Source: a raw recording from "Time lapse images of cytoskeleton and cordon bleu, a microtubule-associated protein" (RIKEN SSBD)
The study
The authors ask how microtubules affect condensate formation and actin assembly by the actin nucleator Cobl (cordon-bleu) at epithelial junctions. They combine recordings of cells with assays on purified proteins.

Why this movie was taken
It is one of a set of cell-free TIRF assays made to compare actin polymerization under different mixtures, including actin alone and actin with microtubules but no Cobl. Here 1 µM rabbit skeletal muscle actin (20% Alexa Fluor 488-labelled, grey) was mixed as monomers with 100 nM purified full-length mouse Cobl and 8 µM taxol-stabilized microtubules (concentrations from the general protocol). Only actin is imaged; Cobl and microtubules are not visible. Inactivated (NEM) myosin on the glass tethers filaments; 0.5% methylcellulose, room temperature. Single field, 82 µm wide (0.16 µm per pixel); 91 frames, 10 s apart, 0 to 15 min. Time zero is the first frame; the delay after mixing is unknown. Lightly smoothed, fixed contrast, no bleach or drift correction; brightness is not comparable with other movies.

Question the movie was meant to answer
How do the number, length and arrangement of actin filaments change over time when Cobl and microtubules are both present?

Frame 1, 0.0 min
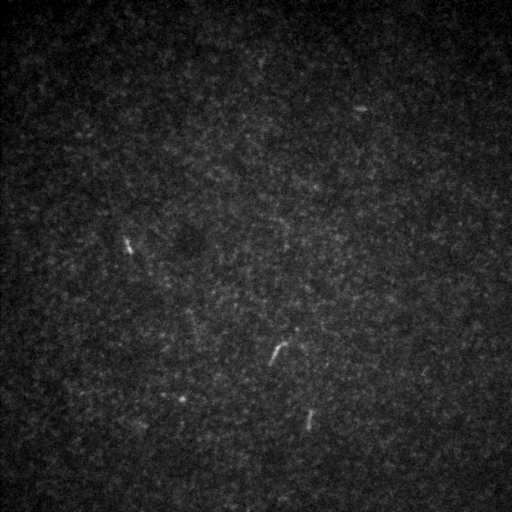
Actin monomers are only beginning to assemble here. Just four distinct filaments, about 2 to 5 µm long, lie on the glass, with a compact spot and a few faint curved traces that may be filaments lying less close to the surface. The diffuse speckle is mostly unassembled labelled actin in solution.

Spontaneous assembly is limited by nucleation, because actin dimers and trimers fall apart faster than they grow. Once a stable seed forms, monomers add mainly at its barbed end; at 1 µM, other work finds about 1.5 to 2 µm per minute in dilute buffer (PMC10216264). At that rate these filaments would be only a few minutes old, but their age depends on the rate in this mixture. Cobl binds monomers through its WH2 domains and is thought to bring them together into a nucleus (PMC4559358). NEM-myosin holds filaments at the surface, and methylcellulose confines them there but can also promote bundling (PMC2443286).

The experiment asks how filament number, length and arrangement develop when Cobl acts alongside microtubules. Both are invisible, so nothing here shows whether a filament began at Cobl or lies along a microtubule. New filaments appearing would report nucleation or landing, lengthening would report elongation, and shared tracks or brighter strands would suggest alignment or bundling. Attributing any of these to Cobl needs the control movies.

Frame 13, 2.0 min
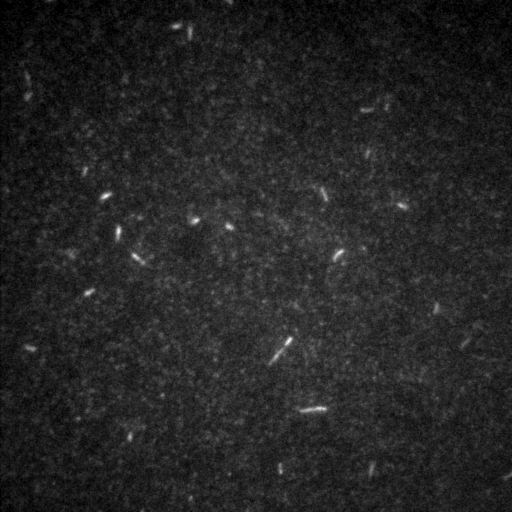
Far more actin filaments are now on the glass, while the existing ones have barely lengthened: the count rises from four to roughly 25, mostly after the first minute. The newcomers are only about 1 to 3 µm long, and several appear at nearly that size within 20 s, faster than growth in place would allow. They probably nucleated in solution and then settled under methylcellulose and caught on NEM-myosin, so the rise reflects landing as well as nucleation. Many short rods outshine the longer filaments and may be small bundles.

The central filament grew only about 1 µm, its lower neighbour slightly more, and another hardly at all. This is well below the 1.5 to 2 µm per minute reported for free 1 µM actin, so the first filaments may have formed well before recording began. Cobl need not be what slows them: isolated filaments in the actin-alone and actin-plus-microtubule movies lengthen no faster, so less polymerizable actin, surface tethering or the medium are at least as likely. Several filaments swivel, suggesting sparse tethering, and no shared alignment is apparent.

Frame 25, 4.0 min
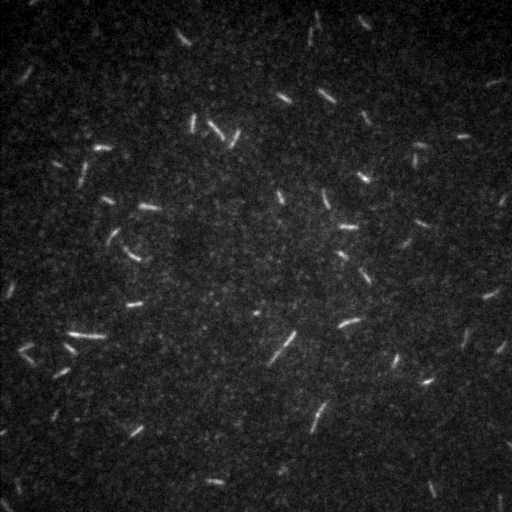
Actin is now both gaining filaments at the surface and elongating. The count stays near 25 until about 2.7 min, then climbs to roughly 55. Typical filaments lengthen from 1 to 3 µm to about 2 to 4 µm, so the added polymer is not just more stubs. Landing still contributes: some rods seen at 2.0 min vanish within 20 s while others arrive already formed, so capture is reversible and the count is not a pure nucleation rate.

The central filament and its lower neighbour each gain a little over 1 µm, about 0.6 µm per minute, still well below what free 1 µM actin should support. One filament near the left edge roughly doubles to 6 µm in under a minute; it probably overlapped or annealed with a neighbour.

Filaments bend and swivel, and a brief V-shaped pair separates again, suggesting contact rather than a stable branch. Orientations remain mixed, with no sign of shared tracks, though that cannot exclude microtubule binding.

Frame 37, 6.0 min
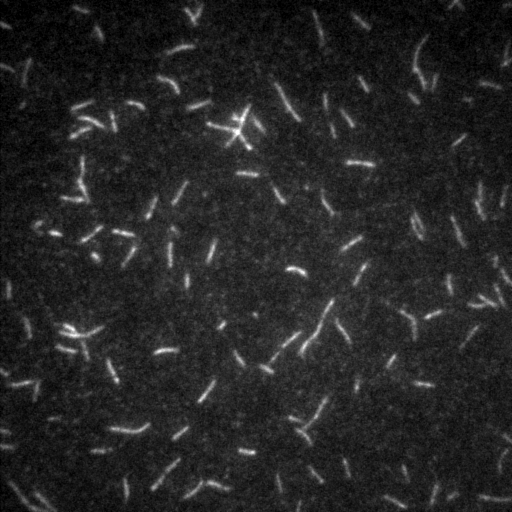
Actin is still adding filaments faster than it lengthens them, and some now gather into joined clusters. The surface count roughly doubles to just over 100, while typical filaments reach only about 3 to 5 µm. The central filament and its lower neighbour each gain about 0.5 µm, slower than before, so the new polymer is mostly in additional filaments, nucleated or newly landed. Monomer loss or end-blocking could explain the slowing. A roughly 10 µm strand beside the central filament appears within about 20 s, so it must have landed or formed by overlap or annealing.

In the upper-centre cluster, separate filaments meet in a V by 4.7 min, then others join until several arms radiate from a bright hub; a smaller cluster near the left edge also persists. This updates my contact-only reading: some junctions last over a minute. Their arms arrived already formed, and no Arp2/3 is listed, so this is probably capture rather than branching. Cobl cross-linking, a NEM-myosin patch, methylcellulose crowding or an unseen microtubule could hold them.

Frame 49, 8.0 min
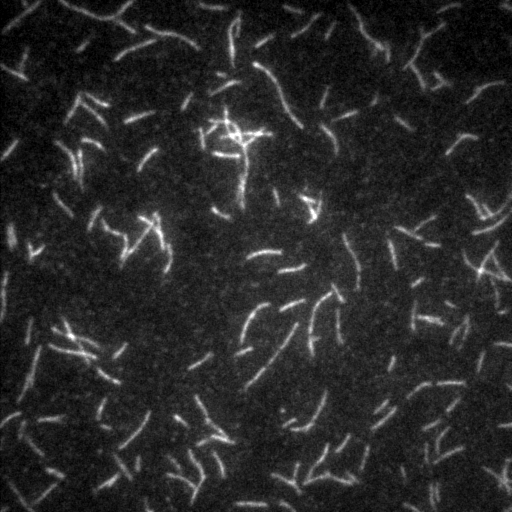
Actin is still accumulating as it shifts from mostly separate filaments to connected clusters and chains. Total filament length on the glass rises by about 70% over the interval, to roughly 770 µm, although countable filaments rise only to perhaps 120 to 130 because overlaps now hide some; typical singles reach about 3 to 6 µm. The longest single jumps come from joining: the strand right of the upper-centre cluster goes from roughly 8 to 13 µm in 20 s, far too fast for monomer addition, so it probably annealed or overlapped. The central filament now tangles with its neighbours, so its growth can't be followed.

The upper-centre hub stays in place while its arms change: they fan out, pack side by side by 7.7 min, then splay again with a long tail. That favours a local sticky site with reversible attachments over a rigid bundle. A second cluster, below and left of it, starts as a V and recruits filaments into a zigzag. Cobl could cross-link these, but NEM-myosin or crowding could too. The long strands curve, which argues against extended alignment along stiff microtubules, though not against contacts at points.

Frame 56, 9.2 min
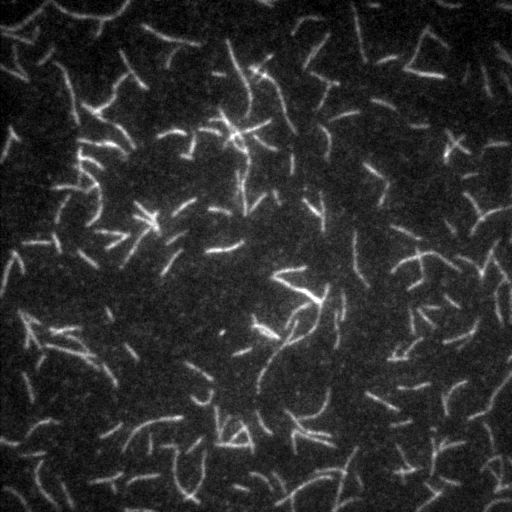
Actin is being added and reorganized at the same time: total filament length on the glass rises by about a quarter, to roughly 960 µm, while filaments gather onto persistent focal points. The upper-centre cluster resolves into an aster, with five or six arms meeting at a bright core by 8.7 min. The core stays nearly fixed as arms swing and exchange, and its roughly 11 µm tail barely lengthens but picks up side filaments near its far end.

The zigzag cluster below and left gathers several filaments at one end of its long stem, forming a second compact star, while the V on its other side detaches by 9.2 min. An upper-left cluster focuses briefly at 9.0 min, then opens into a chain. Junctions therefore differ in stability, as expected for multivalent but reversible attachment. Cobl-rich foci could provide this, but so could NEM-myosin patches or hidden microtubule contacts.

Near the central filament, separate strands join into a bent, brighter one between 9.0 and 9.2 min, probably by overlap or bundling. Arms still point in many directions, so clustering is not producing shared alignment.

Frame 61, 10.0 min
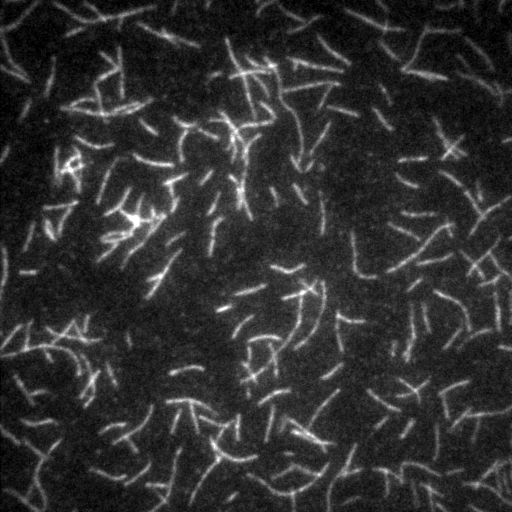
Actin clusters are now growing by gathering neighbouring filaments, and they loosen and refocus as they do. The star below and left of the upper-centre aster goes from about five arms to ten or more, drawing in nearby short filaments. It opens into a loose mesh at 9.8 min, then tightens around a bright core by 10.0 min. Farther left, the zigzag chain collapses into an aster by 9.5 min, loses its core at 9.8 min and regains a compact tangle within about 1 µm of the same place.

Refocusing in place favours a persistent local sticky site over chance overlap. NEM-myosin should not pull, so diffusion and reversible capture probably drive this; Cobl cross-links, a myosin patch or a hidden microtubule could hold the site.

The upper-centre aster meanwhile loosens along its tail, and the bent central strand opens into thinner, separate strands, so its brightening was overlap rather than a stable bundle. New actin keeps arriving underneath this: total surface filament length rises by about a fifth, to roughly 1,170 µm, with typical single lengths still about 3 to 6 µm.

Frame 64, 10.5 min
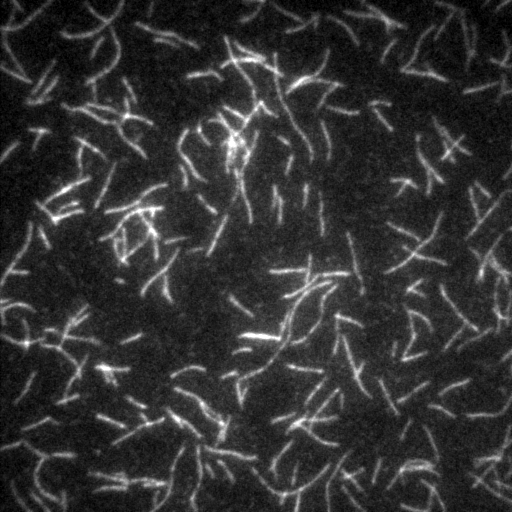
Actin clusters are coming apart and re-forming within tens of seconds, while total surface filament length still climbs by some 6 to 8% and separate filaments stay about the same length. The star below and left of the upper-centre aster loses its bright core and opens into a polygonal mesh by 10.5 min, though filaments still meet within about 2 µm of the old core. Farther left, the compact tangle briefly becomes a brush, with several near-parallel filaments trailing from a bright head at 10.2 min. By 10.3 min it has split into separate filaments and small Vs. The upper-centre aster does the reverse, loosening and then regaining a bright core by 10.5 min.

The left tangle's loss weakens my claim that it marked a persistent sticky site; the upper-centre hub still fits one. Many weak, reversible contacts would explain both behaviours, because a cluster survives only while enough of them hold. Cobl could supply these, but so could NEM-myosin or crowding. The brush shows that local alignment can occur, but here it lasted only about 10 s.

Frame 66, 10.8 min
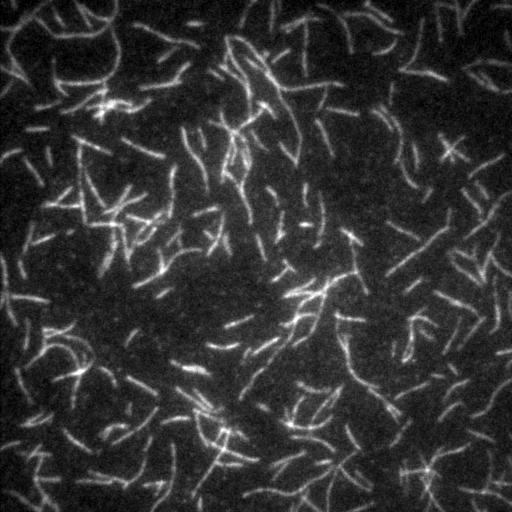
Actin junctions keep exchanging filaments, but some sites hold while others fail. At the upper-centre aster the crowded core thins to a narrow meeting point by 10.7 min. That point stays within about 1 to 2 µm of its old place, while the arms below it splay and then converge on the tail. This supports a persistent anchor with a changing set of filaments. A small star near the right edge also stays put.

The mesh below and left does the opposite: it tightens around a bright bar at 10.7 min, then spreads into Vs by 10.8 min. The upper-left filaments gather side by side, then become a compact tangle, and a new star forms at lower right. Right of and below the central strands, a filament lengthens from roughly 11 to 17 µm within 20 s, probably by end-to-end contact or annealing.

Total surface filament length still rises by about 5% in these 20 s, so actin keeps arriving beneath the rearrangement. Reversible Cobl, NEM-myosin or hidden microtubule contacts all remain possible.

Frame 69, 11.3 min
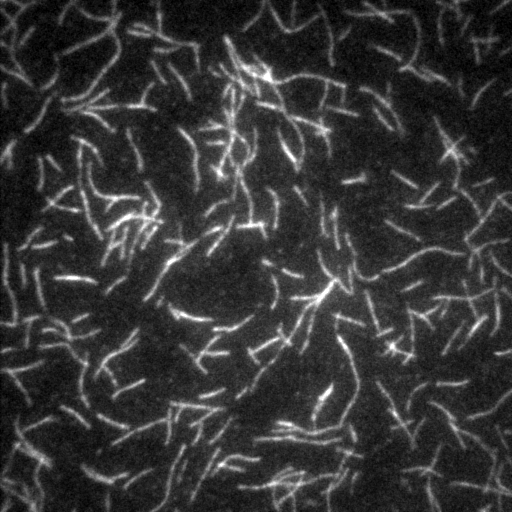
Actin is still exchanging partners around a few fixed sites, while total surface filament length climbs by another 6 to 7% and separate filaments show no clear lengthening. The upper-centre aster's meeting point stays within about 1 µm while its arms turn over. At 11.2 min one arm contacts the neighbouring filament to its left, making a bridge that is gone by 11.3 min. The small star near the right edge also holds, strengthening the case for durable local anchors.

Below and left, the mesh becomes a set of near-parallel short filaments at 11.0 min, gathers along a bright stem at 11.2 min, then hangs like a comb from a curved filament. Local alignment therefore recurs, but its pattern keeps changing, and the curved backbone argues against a stiff microtubule template. Methylcellulose crowding with weak Cobl or NEM-myosin contacts could be enough.

The upper-left tangle merges into a bright strand, then fans out again, so that brightening was reversible overlap. A new focus forms above the upper-centre aster.

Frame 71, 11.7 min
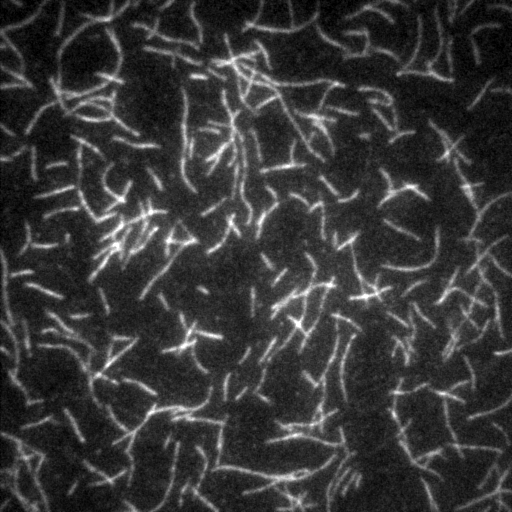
Actin keeps rearranging around a few stable anchors, while surface filament length creeps up by some 4 to 7% and separate filaments show no clear lengthening. In the central cluster, the bright stem unzips into three or four side-by-side strands by 11.5 min, then becomes an open lattice by 11.7 min, though its upper end hardly moves. The tight side-by-side contact was therefore weak and reversible, while one end may be held.

The upper-centre meeting point again stays put. The right-edge star loosens at 11.5 min and refocuses in place, as an anchor would allow. The new focus above the upper-centre aster brightens, then opens by 11.7 min, yet its filaments still cross close to the same place, so the brightness was transient but the site may not be.

Right of centre, a wavy strand of roughly 22 µm separates within 10 s, leaving a piece of about 14 µm. That looks like an end contact coming apart, so some of the earlier length jumps may have been contact rather than annealing. Cobl, NEM-myosin or hidden microtubules could still hold these sites.

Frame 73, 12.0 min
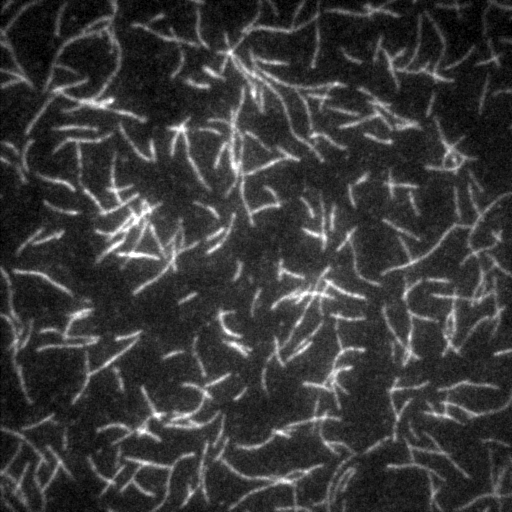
Actin is still regrouping while more arrives: surface filament length rises by 3 to 4%, separate filaments show no clear lengthening, and clusters differ sharply in how well they hold. The upper-centre aster's arms draw in along its tail by 12.0 min but still cross within about 2 µm of the old meeting point. About 13 µm above it, the newer focus narrows to a sharp point, with filaments sweeping away like a brush. Two neighbouring sites thus keep exchanging filaments in place, as held sites with exchangeable arms would. The right-edge star also stays put, its bright core at 11.8 min opening into a small ring, probably arms crossing around a gap.

Below and left of centre, a five-armed star instead collapses into a short bright bundle within 10 s, then breaks into separate pieces. The central lattice gathers back into a bright crossing.

Right of centre, a J-shaped filament keeps one end nearly fixed while its free end swings out and meets a neighbour, showing how thermal motion can link filaments into longer strands without growth. Cobl, NEM-myosin or microtubule contacts could each hold these sites.

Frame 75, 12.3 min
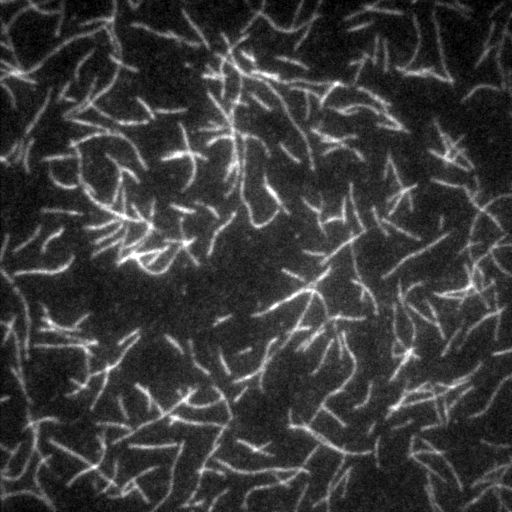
Actin continues to regroup as surface filament length rises by another 3 to 4%, and the gathering leaves an actin-poor gap between the left and central clusters. A short hooked filament and its neighbours there line up into a roughly 10 µm curved strand at 12.2 min, which is gone by 12.3 min. That again looks like loose end contact rather than annealing, with the pieces drifting away or lifting off the glass.

In the left cluster, the bright crossing opens into a ladder of short filaments, then a comb of near-parallel teeth along a curved backbone. This arrangement recurs near where it appeared at 11.3 min, so it is probably a favoured packing, though the bend still argues against a straight microtubule template. The central lattice tightens into a bright strand about 14 µm long with filaments splaying from its bend.

The upper-centre aster still crosses within about 2 µm of its old meeting point, while the focus above it broadens. The aster's long tail turns up into a J by 12.3 min, its end meeting a short filament that lay there: contact, since 10 s is too short for such growth. The right-edge ring closes back into a star. These sites remain consistent with local anchors, whether Cobl, NEM-myosin or microtubules.

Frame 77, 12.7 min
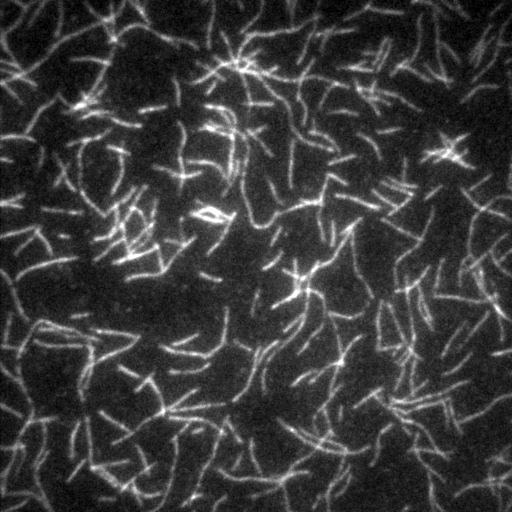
Actin keeps regrouping around held points, while surface filament length rises by a further 3 to 5% without clear lengthening of separate filaments. Above the upper-centre aster, filaments gather along a bright band at 12.5 min and focus into a many-armed star by 12.7 min, within about 3 µm of where that focus had narrowed to a point, so this site too seems durable.

The upper-centre aster narrows to a brush at 12.5 min. One of its arms briefly meets the tip of a filament descending from the focus above, then they part, while its other arms spread into a bracket-like comb. The right-edge star gathers its arms into a compact core in place.

The aster's tail, now hooked into a J, hardly moves at its bend while its free end changes partners, linking by 12.7 min to a strand on its right. This fits a tethered body with a mobile end, probably joined by contact rather than growth.

The left comb opens into a crossed lattice, so its parallel packing was again temporary. NEM-myosin could hold the fixed points, with Cobl or crowding supplying reversible contacts; hidden microtubules remain possible.

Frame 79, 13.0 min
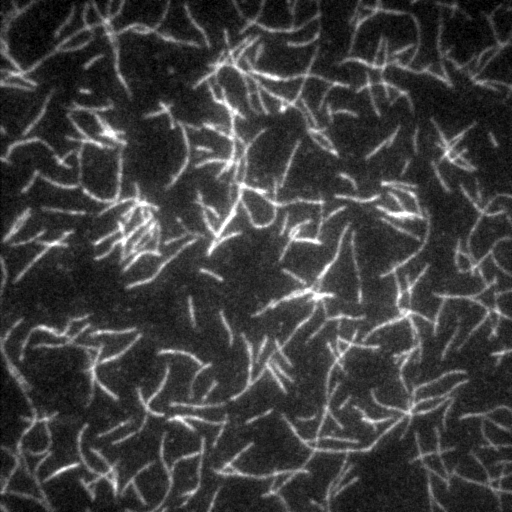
Actin is now being linked between neighbouring clusters, while total surface filament length continues its slow rise and separate filaments show no clear lengthening. At 12.8 min, filaments from the focus above the upper-centre aster reach the bracket-like comb below it, and by 13.0 min a chain of roughly 30 µm runs down past the J-shaped filament's bend. Far too fast for elongation, this is end and side contact. At its lower end, a lens-shaped loop of filaments collapses into a bright star, then opens into a forked strand: overlap, not stable bundling.

The focus itself loosens, and the right-edge star thins, but both still cross near their old sites. The J's bend again holds while its free end leaves the strand on its right and curls upward, consistent with a tethered body. The left lattice packs densely under a curved cap.

Weak contacts between held points could thus build a loose network without motor pulling. Cobl could supply them, but NEM-myosin, crowding or hidden microtubules remain possible.

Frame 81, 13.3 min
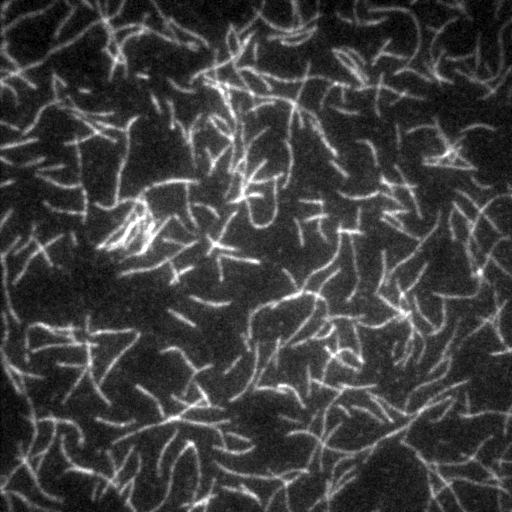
Actin is breaking some of the links it made at 13.0 min while keeping its held points, and surface filament length still rises by 3 to 5% without clear lengthening of separate filaments. The forked lower end of the long chain separates by 13.2 min, and its filaments regroup into a small detached star by 13.3 min. The chain was therefore held by weak contacts, not annealing. The J-shaped filament's bend stays put throughout, as expected for a tethered body.

In the left cluster, the crossed lattice packs into dense, near-parallel oblique filaments beneath its cap, the third time this comb-like packing has appeared here. Crowding plus weak cross-links could favour it. The central star does the opposite, opening from a bright core into separate curved strands.

At lower right, a kinked chain straightens into a roughly 25 µm strand with filaments alongside. A hidden microtubule could guide that, but so could chance alignment under methylcellulose. The right-edge star keeps its core while its lower arms swing into a triangle.

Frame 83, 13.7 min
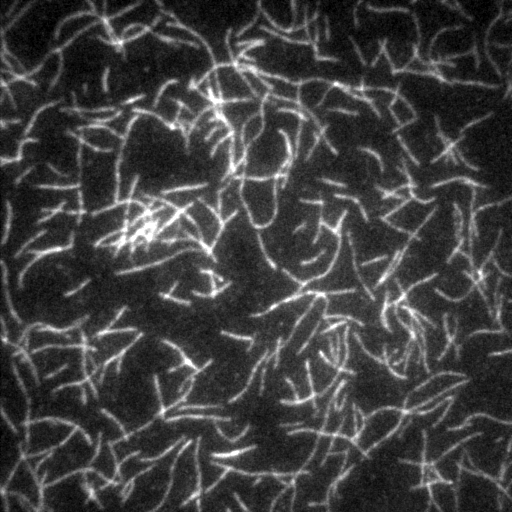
Actin filaments keep trading weak contacts around held points, as surface filament length rises by about 3% with no clear lengthening of separate filaments. In the left cluster, the near-parallel packing turns more upright by 13.5 min, then crosses into a dense mesh with a bright core. Filaments stay gathered here while losing their alignment, so what holds them together does not fix their angle; flexible Cobl links or crowding could do this.

The small star that detached from the long chain loses its arms but keeps a meeting point nearby, which curved filaments now connect to the left cluster. The J-shaped filament's bend again stays put, and by 13.7 min a filament about 7 µm long lies just below it, arriving too fast for growth.

At lower right, the straight 25 µm strand bends and opens into loops, weakening my suggestion of microtubule guidance there. The right-edge star opens its triangle into crossing arms without leaving its site, still consistent with a local anchor such as NEM-myosin.

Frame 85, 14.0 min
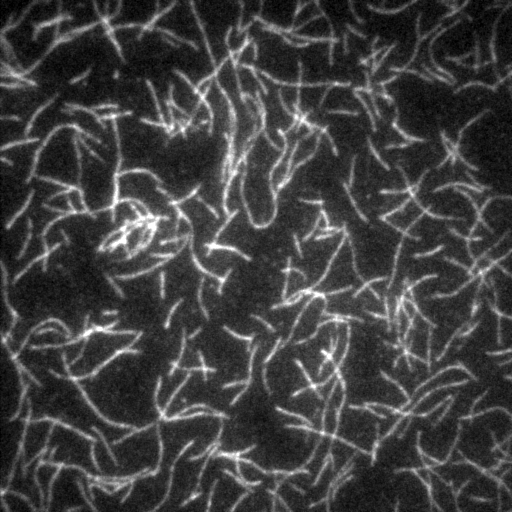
Actin is turning focused contacts into side-by-side packing and back, while surface filament length keeps edging up, by 2 to 3%, and separate filaments show no clear lengthening. Just left of the J-shaped filament's bend, several filaments converge on a bright point at 13.8 min, then spread into long, upright, near-parallel strands by 14.0 min. The strands are wavy and rearranged within 10 s, so weak lateral contacts under crowding explain them better than a rigid bundle or a straight microtubule template.

The J's bend still holds. The filament just below it is gone by 13.8 min, and a strand bridging its two sides sags and then disappears, so both were loose partners. At lower left, a V-shaped junction also keeps its vertex while its arms change, suggesting another local anchor. NEM-myosin could hold such points.

The left mesh opens into an oval ring of curved filaments around a small gap. The filaments stay gathered while their angles change again, as flexible Cobl links or crowding would allow.

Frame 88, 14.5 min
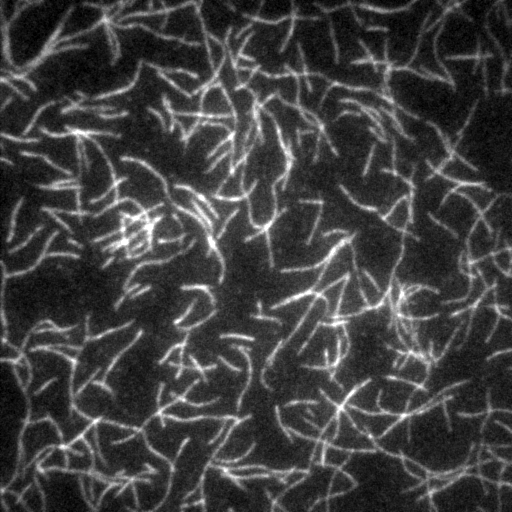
Actin keeps swapping contacts around held points, while surface filament length still edges up, by 2 to 4%, with no clear lengthening of separate filaments. In the left cluster, the oval ring collapses onto a bright crossing at 14.2 min, then opens into a square-like lattice by 14.5 min. Filaments stay gathered while switching from curved to crossed packing, again suggesting links that do not fix their angle.

The long upright strands left of the J-shaped filament's bend break up into shorter, oblique pieces, so their alignment was temporary. Between that bend and the left cluster, filaments gather side by side along a curved strand of roughly 25 µm within 10 s. This is assembly by overlap, too fast for monomer addition, and its curve does not suggest a straight microtubule template.

The J's bend holds, although two short filaments now cross it. The right-edge star and lower-left vertex also stay put while their arms change. Immobile NEM-myosin remains a plausible anchor, with Cobl or crowding probably supporting the reversible links.

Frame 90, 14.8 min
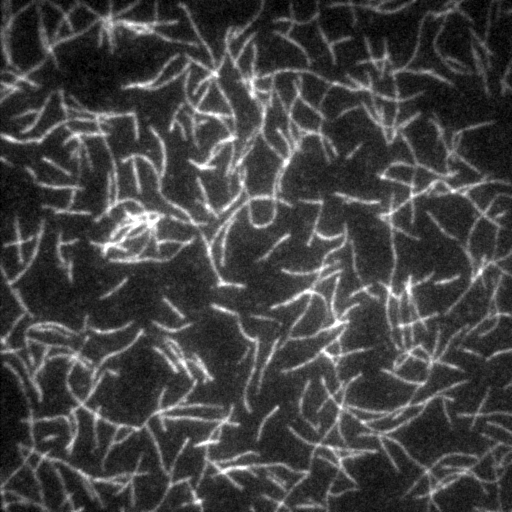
Actin is still exchanging side contacts around held sites, and new filament is still being added as the recording nears its end: surface filament length rises by another 2 to 3%, so assembly has slowed but not levelled off, while separate filaments show no clear lengthening. In the left cluster, the square-like lattice skews, then gathers by 14.8 min into oblique filaments around a bright core, with a curved filament beneath. This again fits links that hold filaments together without fixing their angle.

Side partners leave the roughly 25 µm curved strand by 14.7 min while its thin backbone remains, so that gathering was reversible overlap. The J-shaped filament's bend sheds its crossing filaments but stays put, and a new filament arches across its arms. Below and right of it, a looped tangle opens into near-parallel upright strands.

An upper-left star and a lower-right crossing keep their meeting points as their arms change. Immobile NEM-myosin could anchor them; Cobl or hidden microtubules remain possible, because neither is visible here.

